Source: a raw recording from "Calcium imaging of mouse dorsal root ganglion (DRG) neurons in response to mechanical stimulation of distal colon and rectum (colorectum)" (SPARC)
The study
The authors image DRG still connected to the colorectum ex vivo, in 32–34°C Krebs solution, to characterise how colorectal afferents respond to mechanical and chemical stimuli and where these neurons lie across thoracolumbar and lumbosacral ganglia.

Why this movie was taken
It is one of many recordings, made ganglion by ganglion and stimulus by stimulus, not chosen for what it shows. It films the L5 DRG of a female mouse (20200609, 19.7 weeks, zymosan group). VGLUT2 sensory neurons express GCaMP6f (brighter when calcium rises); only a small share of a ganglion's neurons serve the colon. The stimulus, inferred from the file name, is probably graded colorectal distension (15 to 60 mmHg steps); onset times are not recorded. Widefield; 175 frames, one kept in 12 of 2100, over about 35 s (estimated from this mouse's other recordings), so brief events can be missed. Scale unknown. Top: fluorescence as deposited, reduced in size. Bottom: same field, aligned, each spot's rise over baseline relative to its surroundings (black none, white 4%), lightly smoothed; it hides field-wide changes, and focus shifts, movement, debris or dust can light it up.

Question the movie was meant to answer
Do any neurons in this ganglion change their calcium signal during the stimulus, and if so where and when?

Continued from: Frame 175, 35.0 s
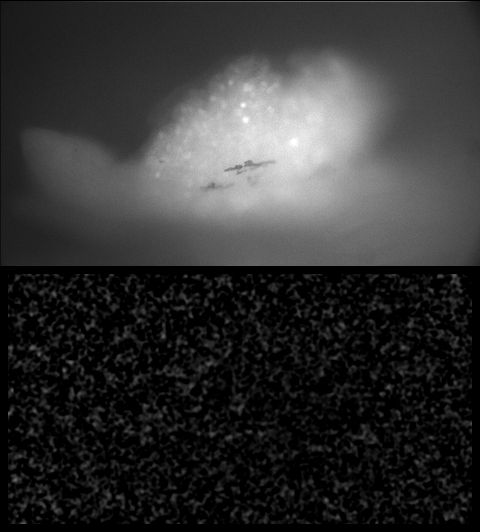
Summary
L5 sensory neurons keep their cell bodies in this ganglion. Those supplying the colon convert wall stretch into spikes. Spikes reaching the soma open calcium channels, and GCaMP6f brightens until the calcium is cleared. Over 35 s, about 110 resolved, cell-like spots each held their local brightness to within about 1%, so none visibly carried the load of a strong, sustained spike train.

What changed was the ganglion's position. It was displaced four times, at about 4.8–9.5, 11.2–16.1, 17.7–22.5 and 24.2–29.1 s, each time farther (from roughly a third to two thirds of a bright soma's width) and each time springing most of the way back. Four ascending 5 s pressure steps are the published protocol in a similar preparation (PMC6513768), so these movements probably mark the distension. Crescents switched from lower to upper rims with each displacement because fixed dust appears to slide across the registered tissue.

Three weak sites were more cell-like: a soft patch on the blurred far flank (17.3–20 s), a spot on the blurred upper margin (clearest at 24.7–25.3 s), and a separate upper-flank spot (29.2–32.2 s). None gave a convincing transient.

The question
Partly answered. No neuron showed a calcium change that could be separated from movement, so I cannot give a confident responder, place or time. The resolved somata were unchanged from 0.0 to 35.0 s, including during all four probable distension steps. The same measurement did find clear rises of 8–11% in a distension recording of an S1 ganglion from another mouse, so strong responders would have been seen.

The step times are inferred. A second distension recording of this ganglion shows four similar growing displacements, and the S1 recording shows four episodes; this ganglion's mucosal shear recording lacks the pattern. However, a T13 recording, also probably of distension, shows only slow drift, and no pressure trace is available.

This argues against strong, sustained firing in the in-focus cells. It does not show that L5 lacks colonic input: colorectal afferents may fire only a few spikes near threshold (PMC6513768), and brief, deep or field-wide signals could be missed.

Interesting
1. The far-flank patch rises from about 17.1 s, peaks near 18.3 s at about half a percent and fades over some two seconds while the ganglion is still displaced. A deep neuron is possible (low confidence), but the rise precedes the third displacement and the mark creeps as it fades. Refocusing there, recording at full rate and repeating timed distension would test it.

2. The upper flank has two distinct flickering sites. The margin site lights soon after the second, third and fourth displacements begin, but also later without one, and it flickers in the shear recording, so edge movement is likelier than a distension response. The inner site peaks at 31.0 s with the ganglion still, but its centre wanders by more than a cell's width, which suits a particle or focus change. A calcium-insensitive reference label would separate these from neurons.

3. The ganglion's displacement may itself report the stimulus: its size grows from step to step. Recording colonic pressure alongside displacement would test whether it can time unlabelled recordings.

4. A few somata stay much brighter than their neighbours. They may express more indicator, hold higher resting calcium or be damaged. Some are saturated in the fluorescence image shown here, so its steadiness cannot exclude change in them; the change map shows none. A reference fluorophore, a viability dye and a final depolarising potassium challenge would help.

